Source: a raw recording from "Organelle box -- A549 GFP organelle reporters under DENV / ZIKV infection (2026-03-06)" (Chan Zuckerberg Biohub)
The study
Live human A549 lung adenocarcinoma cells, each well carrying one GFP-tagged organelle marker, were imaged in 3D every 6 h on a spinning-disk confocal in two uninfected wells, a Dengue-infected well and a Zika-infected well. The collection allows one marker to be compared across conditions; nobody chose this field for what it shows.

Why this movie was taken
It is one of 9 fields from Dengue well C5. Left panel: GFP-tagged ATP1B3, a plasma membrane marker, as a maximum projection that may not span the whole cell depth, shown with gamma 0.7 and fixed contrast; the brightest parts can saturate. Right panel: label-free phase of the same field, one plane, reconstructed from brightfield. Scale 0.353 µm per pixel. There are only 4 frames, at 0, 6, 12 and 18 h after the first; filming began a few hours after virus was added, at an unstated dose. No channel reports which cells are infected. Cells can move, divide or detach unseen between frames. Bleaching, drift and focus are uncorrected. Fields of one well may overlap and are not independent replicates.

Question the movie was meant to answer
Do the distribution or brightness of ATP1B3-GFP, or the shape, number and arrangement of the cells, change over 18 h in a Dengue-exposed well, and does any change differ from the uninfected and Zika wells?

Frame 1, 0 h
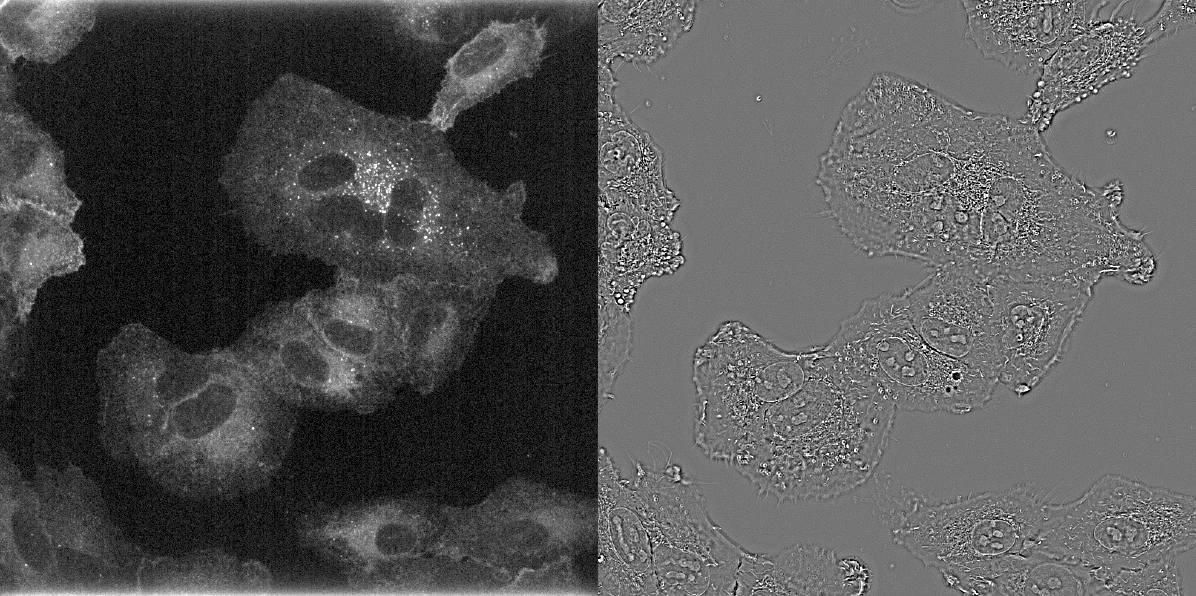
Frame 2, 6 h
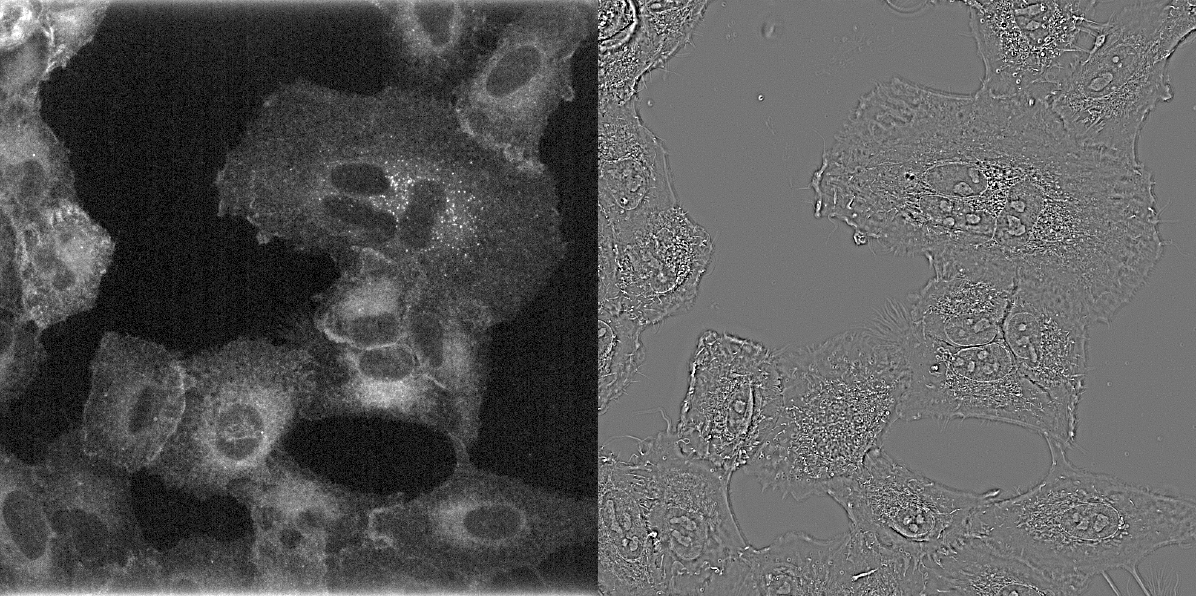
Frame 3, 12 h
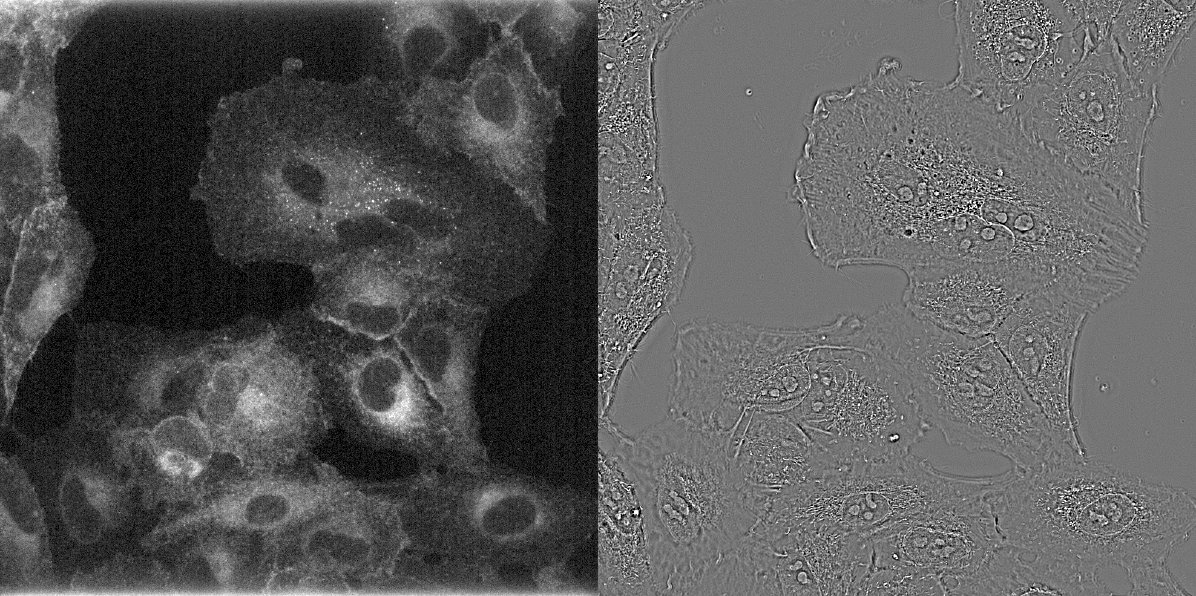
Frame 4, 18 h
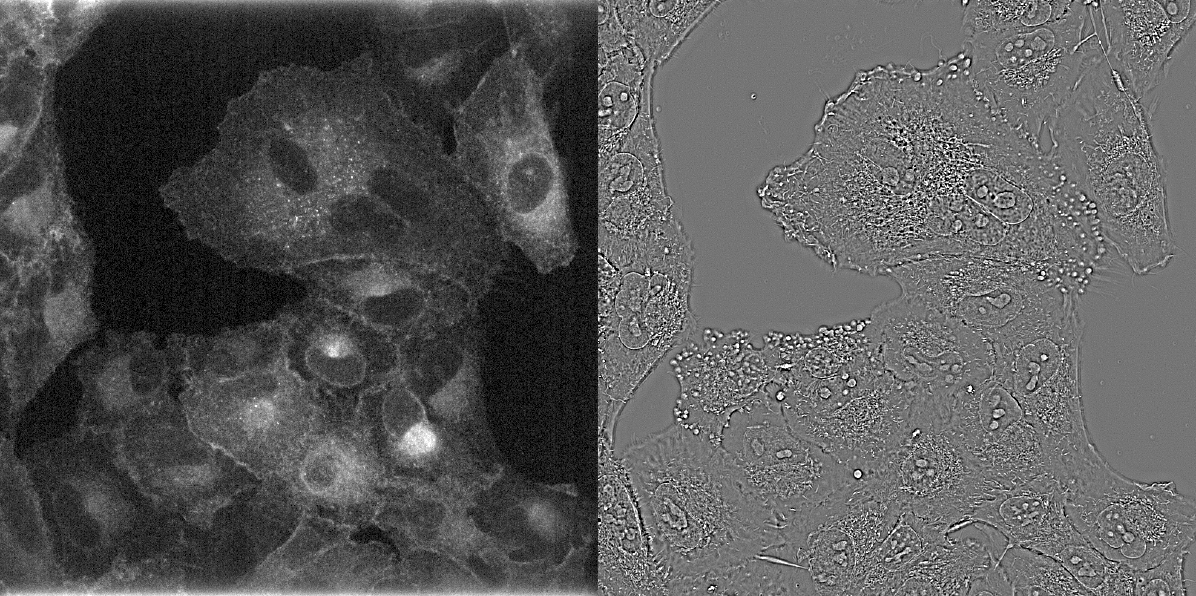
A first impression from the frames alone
Compact ATP1B3 masses sit in cells whose remaining cytoplasm looks unusually dim, as if a spread internal pool had been drawn inward. Seen: at 18 h both mass-bearing cells have a very bright patch against a flattened or indented nucleus, a nuclear rim, and a zone of cytoplasm darker than in neighbouring cells. The 12 h crescent cell also has dim cytoplasm to one side. Known: ATP1B3 matures in the ER, and flaviviruses can gather ER into perinuclear replication compartments. Inference: mass and dim periphery together fit redistribution of an existing ER pool better than simple overexpression, which should brighten the whole cell. Thin peripheral cytoplasm, Golgi retention or an aggresome remain possible, and infection is not reported.

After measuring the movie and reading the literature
Membrane-protein clumps beside nuclei in dengue-exposed cells
In one dengue-exposed well, strong compact clumps of a tagged cell-surface pump protein beside the nucleus went from 3 of 63 to 20 of 95 bright patches in 18 hours (1 of 50 in uninfected wells), but tests did not show that the protein had been drawn in from the rest of the cell.

What cannot be tested comes first: there is no infection marker, ER marker, whole-cell 3D total or second Dengue well. The redistribution tests that could be run came out against the reading or did not discriminate.

ATP1B3 is a pump subunit bound for the cell surface, yet much of its GFP lies beside the nucleus in every condition, usually as a broad patch. In all 3 named cells the patch is compact, 5-6 times brighter than its surroundings, 3.5-5.6 um in half-width and hardly saturated, beside a rimmed, often indented nucleus. Dim cytoplasm is clear in 1 of 3, one-sided in 1 and unclear in 1.

The strongest claim kept is a count. Patches with ratio above 3.5 rise from 3 of 63 to 20 of 95 in three Dengue fields, against 2 of 42 to 1 of 50 in two uninfected wells and 1 of 34 to 2 of 29 in one Zika field. It holds at higher thresholds, but 12 of the 20 come from one field, all Dengue fields share one well, and whole-field contrast does not separate wells.

The claim that a spread pool was drawn inward is not supported. The cell followed from 0 to 12 h gained projected signal (1179 to 2113). Across Dengue patches at 18 h, brighter peaks have more local signal and brighter surroundings (slopes 0.62 and 0.50). Equal local totals in compact and other patches also appear in uninfected cells under the same selection. The normalised surroundings of bright Dengue patches stay at 1.15-1.19 throughout and already differed from controls at 0 h. The finding thus neither excludes greater expression nor shows depletion.

A maximum projection could produce part of this: it brightens thick perinuclear cytoplasm, dims thin edges and does not measure protein amount; it may not span the cell. Gamma was undone, but downsizing and clipping cannot be. Projection alone does not easily explain the higher Dengue count at similar coverage, though cell height was not measured.

The likeliest cause, at about 40% and inferred, is perinuclear ER concentration or expansion in some infected cells. The nearest paper opened, PMC10754076, shows ER concentration for Zika, with Dengue in a supplement; PMC9640912 shows rising perinuclear ER signal in live Dengue infection. What remains new is the ATP1B3 count in this well; no such report was found. Co-staining for dsRNA, calreticulin and GM130, with 3D totals over replicate wells, would decide.

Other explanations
1. Golgi or pericentrosomal retention, or an export block, with or without infection: about 20%. For: one-sided site at the nuclear indentation; A is small and sharp. Against: nuclear rim and cloud-like width; inseparable without GM130. 2. Cell thickness, rounding or spacing in a maximum projection, or a well difference: about 20%. For: broad one-sided patches in all conditions; normalised rings already differed at 0 h; within Dengue and Zika fields ratio rises with distance to other patches (rho 0.44-0.56), so spacing affects the measure. Against: this correlation is 0.09 and 0.17 in uninfected fields, and coverage in DENV_3 (0.75) resembles controls (0.72, 0.82). 3. More ATP1B3-GFP in these cells: about 15%. For: tracked cell's total rose, positive slopes, one very bright DENV_2 cell at 0 h. Against: many strong masses lie in fields whose median brightness did not rise. 4. Aggresome, post-mitotic or dying cell: about 5%. Against: normal nuclei and nucleoli in phase. 5. Saturation, drift, focus: <2%.

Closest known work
Nearest, opened in passages: PMC10754076. Flaviviruses concentrate host ER in perinuclear main replication compartments by clustering, merging and inward movement; mainly Zika in HeLa with an ER reporter, DENV in a supplementary figure; rise from 16 hpi. Same: compact perinuclear mass. Differs: ER reporter, viral markers, direct tracking of movement. Left as new here: only that ATP1B3-GFP shows compact masses more often in one Dengue-exposed A549 well. PMC7708840 (opened in passages): Zika makes an intensely labelled ER crescent overlapping dsRNA in U87; other virus and marker. PMC9640912 (opened in passages): perinuclear ER signal rises live over 20 h in DENV-infected U2OS, read as ER expansion; fits rising totals better than redistribution. PMC11915877 (opened in passages): JEV concentrates ER in several lines including A549. PMC7073107 (opened in passages): high CO2 retains Na,K-ATPase beta in the ER in alveolar cells including A549; no virus. PMC8192048 (abstract only): pump maturation in ER. PMC12968617 (abstract only): vimentin cage in DENV/ZIKV. No ATP1B3-dengue paper found.

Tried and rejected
My first draft used equal local total as the best support for redistribution; the same selection gives it in uninfected and 0 h patches, so it is withdrawn. The 18 h difference in raw ring brightness at peak >0.3 (0.135 vs 0.189, p=0.01) is mostly a standing difference plus uninfected brightening, since the field-normalised ring is flat in Dengue. First-pass peaks included puncta and membrane; a median-filtered version replaced it. In the gallery (ratio >3) 18 h hits are nearly all juxtanuclear clouds but several 0 h hits are puncta or membrane. Requiring half-width >=8 px gives 3/60 to 20/87 Dengue, 2/39 to 1/46 uninfected, 0/32 to 2/28 Zika. Whole-field contrast does not separate wells: 18 h Dengue 3.04, 3.62, 2.80; Zika 2.99; uninfected 2.68, 2.98. Median ratios differ little (2.33 vs 2.12). A 12 h dim point fell in a cell-free gap and is discarded. Patches are not cells; nuclei were not segmented; p values pool cells of one well and are descriptive.

